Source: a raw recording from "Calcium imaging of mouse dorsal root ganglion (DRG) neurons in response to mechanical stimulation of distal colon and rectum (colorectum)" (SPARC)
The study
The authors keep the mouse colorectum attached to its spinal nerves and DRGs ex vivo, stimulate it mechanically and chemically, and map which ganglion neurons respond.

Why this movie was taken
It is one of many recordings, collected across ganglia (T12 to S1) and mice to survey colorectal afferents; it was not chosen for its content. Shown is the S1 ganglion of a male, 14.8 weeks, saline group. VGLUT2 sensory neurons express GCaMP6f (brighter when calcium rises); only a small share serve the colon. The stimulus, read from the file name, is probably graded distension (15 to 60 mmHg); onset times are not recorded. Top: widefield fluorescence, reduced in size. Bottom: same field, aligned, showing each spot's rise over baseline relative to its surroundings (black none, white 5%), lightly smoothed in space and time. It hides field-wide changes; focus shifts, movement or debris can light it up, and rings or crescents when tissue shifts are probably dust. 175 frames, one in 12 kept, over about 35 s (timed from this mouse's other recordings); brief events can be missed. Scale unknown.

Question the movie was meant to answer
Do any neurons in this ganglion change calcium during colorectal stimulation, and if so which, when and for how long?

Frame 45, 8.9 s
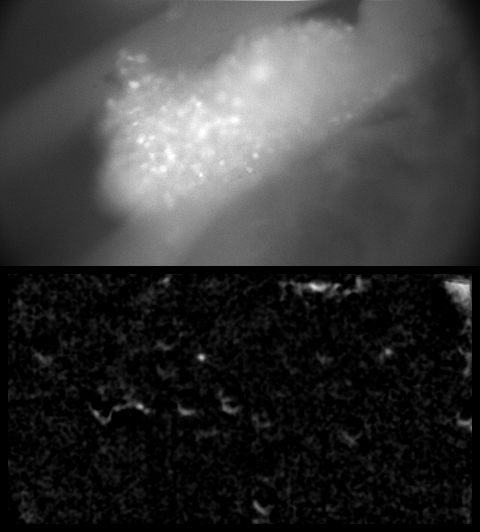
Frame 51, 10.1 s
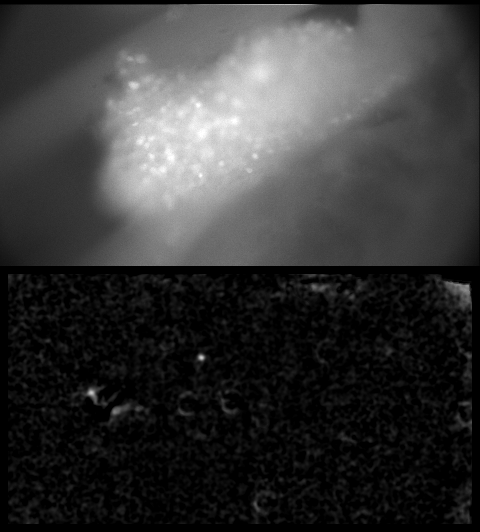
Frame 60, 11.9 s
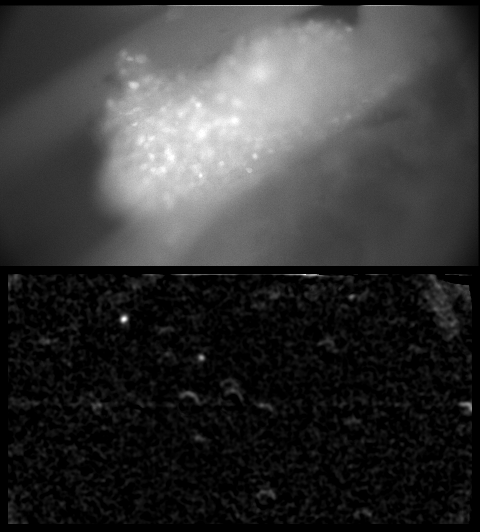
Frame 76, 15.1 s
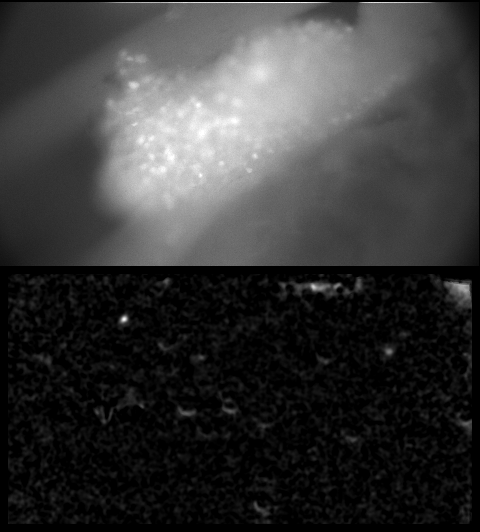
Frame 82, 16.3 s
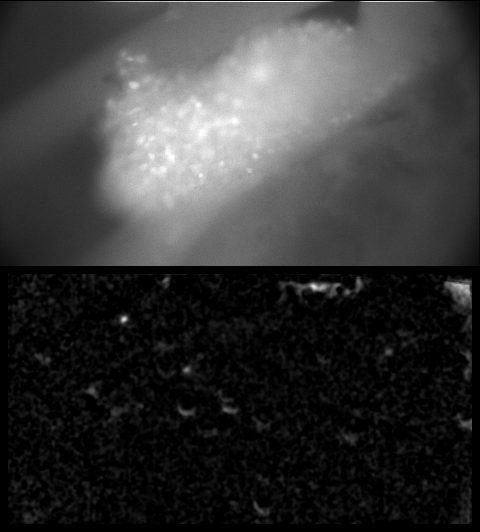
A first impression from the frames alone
Late-onset cell with a similar delay of about 3.5-4 s after three pulls, absent in one, then active without a pull. Seen: rises begin at about 7.2, 13.5 and 27.2 s, roughly 3.6, 3.4 and 4.2 s after pulls one, two and four, each before the release. There is none in the third pull, and a further rise peaks near 31.4 s with no pull. The delay does not shorten as the pulls grow, which argues against a simple stretch threshold reached sooner at higher pressure. Inference: a slower intermediate, such as a reflex gut contraction or a released mediator, could drive it. An intrinsic rhythm close to the roughly 6.5 s pull spacing could also give this match by coincidence, since the peaks at 8.7, 15.5 and about 28 s nearly fit such a period with one beat missed.

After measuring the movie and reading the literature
Late-firing nerve cell, cause of timing unproven
One nerve cell in a mouse sacral ganglion brightened about 3 to 4 seconds into three of four probable gut stretches, stayed quiet in the third, and brightened again after the last stretch ended, but one recording cannot show whether the stretch caused this timing.

The tests that would settle the cause cannot be run: there is no pressure trace, gut video, altered step spacing, contraction block or long unstimulated baseline. What follows concerns one cell in one movie.

A neuron on the lower edge of the hazy end of this S1 ganglion does brighten as the first reader described. In the raw fluorescence it is a compact, cell-sized blob peaking about 3% above its surroundings, while 276 random sites measured the same way stayed near zero (99th percentile at most 0.46%). Motion, dust and the smoothing of the lower panel do not explain it.

The ganglion is tugged four times, for about 5 s each and further each time, which fits the published 15-60 mmHg steps of 5 s. The cell begins to brighten 3.3, 3.2 and 3.9 s into three of the four pulls, with about half a second of uncertainty on the first two, and peaks at or just after release. During pull three it only decays. It brightens again from about 30 s, two seconds after the last release. Another cell responds within about 0.3 s of pulls one and two, so the delay is not an imaging lag.

The delay does not shorten as the pulls grow, so an instantaneous stretch threshold is a poor account. Whether the stretch sets the delay is undecided, and the measurements disagree. For a link: random bursts match the latency spread about 2% of the time, and the shape of the rise repeats across all four pulls more than across random start times (P=0.01, about 0.04 corrected for four cells). Against: picking the best three of four windows gives P=0.125, loosely rhythmic firing near 6.5 s matches 5-38% of the time, and two of three other measured cells here are active off the pull schedule. A strict rhythm fails, because the last two onsets are 3 s apart. I favour intermittent activity tied loosely or not at all to the pulls (about 50%).

The main rival is a delayed event in the gut wall, such as contraction or creep (about 35%). Contraction is known to activate muscular afferents. The field shifts further during holds, but also in the silent third pull.

The cell could not be matched in this mouse's two other S1 recordings. None of four other distension movies showed such a repeating delay, in a search that recovered 19 of 20 injected copies of this cell. The source paper sorts cells by pressure and shear; the text read reports no latency class, and its figures could not be seen. Contraction-sensitive afferents and ongoing ganglion activity are both already known.

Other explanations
1. Delayed mechanical drive, by a gut contraction or wall creep during the hold (about 35%). For: latencies agree within about 0.7 s over pulls of growing size; the four-pull repeatability test (P=0.01); the registration trace steps further during holds (about 13.3 s in pull two, 26.2 s in pull four); a review says muscular afferents are activated by contraction. Against: similar steps in silent pull three (about 18.9 and 20.3 s); the stabiliser quantises motion; gut motion and pressure not recorded.
2. Off-response or nerve movement at release (about 5%). For: peaks coincide with or follow release. Against: rises begin 1-2 s before release; none at the third release.
3. Released mediator (about 5%). Nothing measured supports or excludes it.
4. Instantaneous stretch threshold (about 3%). Against: delay does not shorten with larger pulls and the third is skipped. The cell at (124,51) starts within about 0.3 s of pulls one and two, so the delay is not slow imaging or a mistimed pull.
5. Focus, motion or dust artefact (about 2%). Against: compact blob, null sites near zero, trace does not follow the motion steps.

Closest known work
Nearest: PMC7991386 (opened): same preparation, indicator and 5 s steps; classes defined by pressure threshold and shear, no latency class found in the text read. What is left as new is one cell's late timing in 3 of 4 pulls, with no tested cause.
PMC6513768 (opened in part): 791 colorectal afferents imaged in L5-S1 with the same steps, 8.3% in S1; no delayed class in the passages read. It says GCaMP6f returns to baseline in 1-2 s.
PMC6288476 (passages opened): review stating that muscular afferents are activated by circular or longitudinal muscle contraction; the mechanism rival 1 needs, with no fixed 3-4 s delay in the passages read.
PMC3791392 (passages opened): stretch gives maintained firing in mouse rectal afferent endings with contraction blocked by nifedipine; direct stretch drive, not a delayed response.
PMC11017743 (passages opened): spontaneous calcium activity in mouse L4 DRG under inflammation in vivo; same kind of ongoing activity, different ganglion, organ and condition.

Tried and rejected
Motion, focus and dust: rejected for this cell by the raw-panel correlation and the null sites.
Slow timing of the whole recording: rejected, since another cell starts within about 0.3 s of pulls one and two.
Clock error: the record gives 60 frames/s and the paper 50; observed holds of about 5 s match the 5 s protocol on the 35 s clock.
An apparently rhythmic site in the L2 movie at (370,147) was first taken as a cell; on viewing it sits at a dark speck outside the ganglion and was discarded.
Dust-based subpixel tracking of field motion failed; image-edge position was used instead.
Shear movie as a no-distension control: dropped, since the search recovered only 1 of 5 injected cells there.

